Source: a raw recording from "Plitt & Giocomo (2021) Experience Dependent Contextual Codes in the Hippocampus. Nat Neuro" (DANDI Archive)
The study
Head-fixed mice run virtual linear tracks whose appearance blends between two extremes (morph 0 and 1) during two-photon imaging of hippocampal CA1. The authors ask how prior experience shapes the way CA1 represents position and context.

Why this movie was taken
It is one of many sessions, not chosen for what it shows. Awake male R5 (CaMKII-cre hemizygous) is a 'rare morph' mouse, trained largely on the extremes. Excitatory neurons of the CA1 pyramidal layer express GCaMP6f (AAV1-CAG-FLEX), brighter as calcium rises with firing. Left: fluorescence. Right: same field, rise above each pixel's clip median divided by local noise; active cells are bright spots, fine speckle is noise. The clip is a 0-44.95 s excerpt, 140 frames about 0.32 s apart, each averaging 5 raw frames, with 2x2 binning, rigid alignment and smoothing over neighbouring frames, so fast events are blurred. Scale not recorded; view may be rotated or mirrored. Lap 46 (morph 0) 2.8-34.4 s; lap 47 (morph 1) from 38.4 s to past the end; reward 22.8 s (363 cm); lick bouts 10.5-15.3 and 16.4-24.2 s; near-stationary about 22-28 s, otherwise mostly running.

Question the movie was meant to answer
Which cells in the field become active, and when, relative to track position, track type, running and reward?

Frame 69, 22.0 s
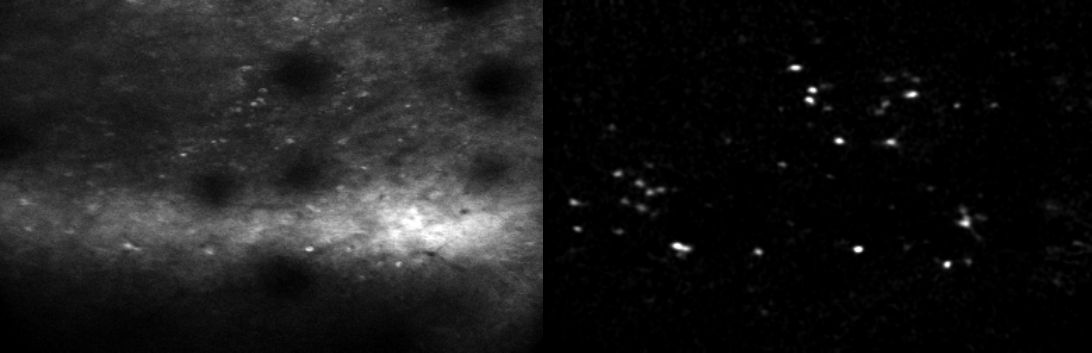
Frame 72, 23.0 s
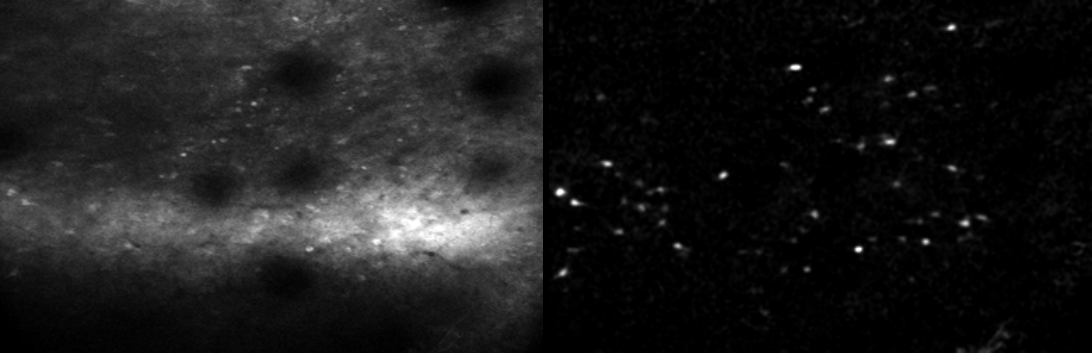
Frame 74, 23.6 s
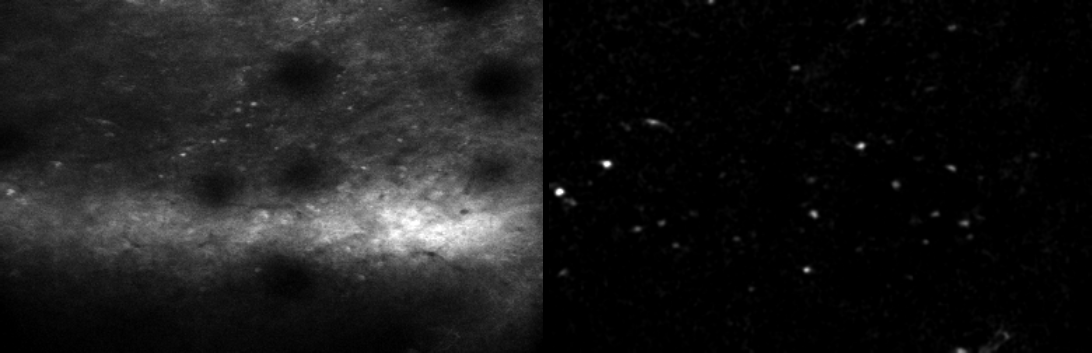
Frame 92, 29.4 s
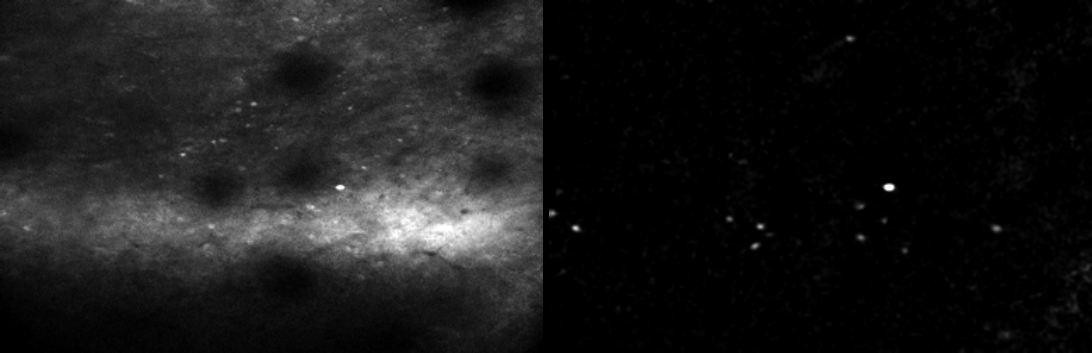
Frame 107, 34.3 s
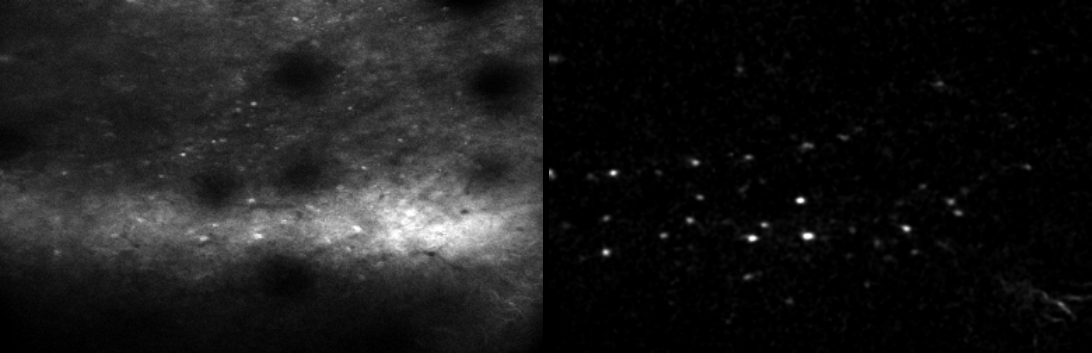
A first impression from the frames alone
The same small group stays lit or relights across the stop and into departure. In the frames, three band-edge sources are bright at 26.8 s. The same positions are faint at 28.1 s and visible at 29.4 and 30.7 s, with a fourth source from 28.1 s. The tailed distal source also recurs at 26.8, 28.1, 29.4 and 30.7 s. At standstill the active set therefore does not turn over completely within about two seconds, as it does in the rest of the movie; a fixed subset recurs while position is fixed at 366 cm. Inference: this could be repeated reactivation of one assembly, a code for the stopping place, or an immobility state that ends at launch. Elsewhere, CA1 assemblies reactivate at rest.

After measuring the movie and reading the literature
Ten cells relight together during one stop
While a mouse sat still on a virtual track after a reward, nine of ten repeatedly active hippocampal cells brightened in at least two of three shared pulses about 1.6 seconds apart, but this much repetition and synchrony also occurs elsewhere in the same clip.

The tests that would settle the meaning cannot be run here: the same cells at another stop, field ripples, and facial movement. Two tests that could be run limit the claim. Chosen the same way in every window, relighting cells are as synchronous here as in the top 5-11% of the clip's own windows, and all active cells together are ordinary. The clip-wide jitter test only reaches its 5% border.

What is seen is nonetheless real activity. The mouse was rewarded at 363 cm, stood still at 366 cm from about 24 s, and moved off around 29-31 s. The field went nearly dark, then a few cells relit in pulses near 27.0, 28.8 and 30.3 s. Ten of 32 active ROIs peaked more than once, and all ten re-rise clearly in the raw panel. Three of ten attend all three pulses, six attend two, one attends one. The first two pulses share more members than the active pool predicts (6 of 9 and 13, p=0.012); the other pairs do not. Static spots and alignment are steady.

The first reader's contrast with the rest of the movie fails. Other windows also reach 31% of cells relighting. Seven of ten cells were dark on arrival at the same place, but darkness outside one's own window is common: 5 of 10 here, median 38% elsewhere.

Other movies are mixed. Stops exceed the rest of their clip in two of six cases; three are ordinary. The most synchronous relighting overlaps a stop or departure in all four other movies with behaviour, a pattern noticed afterwards and worth a planned test.

Processing: averaging five raw frames and 1-2-1 smoothing hide spike timing and could merge brief bursts, so the 1.6 s spacing is coarse, but smoothing cannot create a dip and re-rise. Alignment and median subtraction are excluded as sources by the static spots and by the raw-panel check. The 45 s excerpt is the real limit: it holds one stop, and 'silent elsewhere' covers only this clip.

The best reading, at 0.4, is place- or state-tied cells bursting as the mouse's state shifts before leaving. The nearest paper opened reports in-field CA1 cells firing more at whisker-motion onsets in still mice; rats show reactivation just before departure. Coincidence of ordinary bursts (0.25) and ripple reactivation (0.2) remain open. The source paper was not accessible. This is a modest new example of a known kind.

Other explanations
1. Independent bursts of a few co-active cells that coincide in a sparse period (nothing special about the stop). For: 89th-95th percentile only, ordinary for all active cells, borderline clip-wide jitter test, overlaps 2-3 and 1-3 at chance within the active pool. Against: highest jitter score in the clip; pulses 1-2 overlap p=0.012. Probability 0.25. 
2. Awake sharp-wave-ripple reactivation of an assembly. For: joint bursts in immobility after reward. Against: pulse 3 is at launch, only 3 of 10 cells attend all three, and 7 of 10 were not in the approach sequence; LFP needed and absent. Probability 0.2. 
3. Stop-, wait- or launch-specific cells independent of place. For: dark on approach (7 of 10). Against: being dark elsewhere is ordinary here (5 of 10 vs median 38%); one stop only. Probability 0.12. 
4. Artefact of motion, focus or processing: shift, static spots and raw left panel argue against. Probability 0.03. 
5. One event with slow decay: excluded, 10 of 10 ROIs re-rise in the left panel.

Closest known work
Nearest opened: PMC13400744 (passages and a long section). Same: head-fixed mice at standstill, CA1 in-field cells fire more (about 1.7-fold) at whisker-motion onsets, and ripple reactivations cluster at the reward zone. Differs: electrophysiology with LFP and face video; no imaged group pulsing together seen in the parts read. Left as new: only the imaged example of three partly shared pulses in one stop. 
PMC5697915 (passages): rat reactivation just after arrival and just before movement favours the current trajectory. Same: timing around stops. Differs: decoded trajectories from units. 
PMC12229899 (passages): two-photon CA1 reward-relative sequences; names replay in immobility as future work. Differs: no pulses within a stop in the passages read. 
PMC6428725 (abstract only): interneuron dendrites, different cells.

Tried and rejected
Re-rise counter of a check (its 'mean re-rise count') counted single rises at lag 4 and was dropped; the set overlaps from that call use a rise threshold and are kept. The p<0.0002 of a check is selection-inflated and replaced by the selection-matched rank. 'Silent elsewhere' as a special property was tested and came out ordinary. Motion, focus and slow decay rejected. Source paper could not be opened. Not possible here: same cells at other stops, deconvolution at raw rate, LFP, face video.

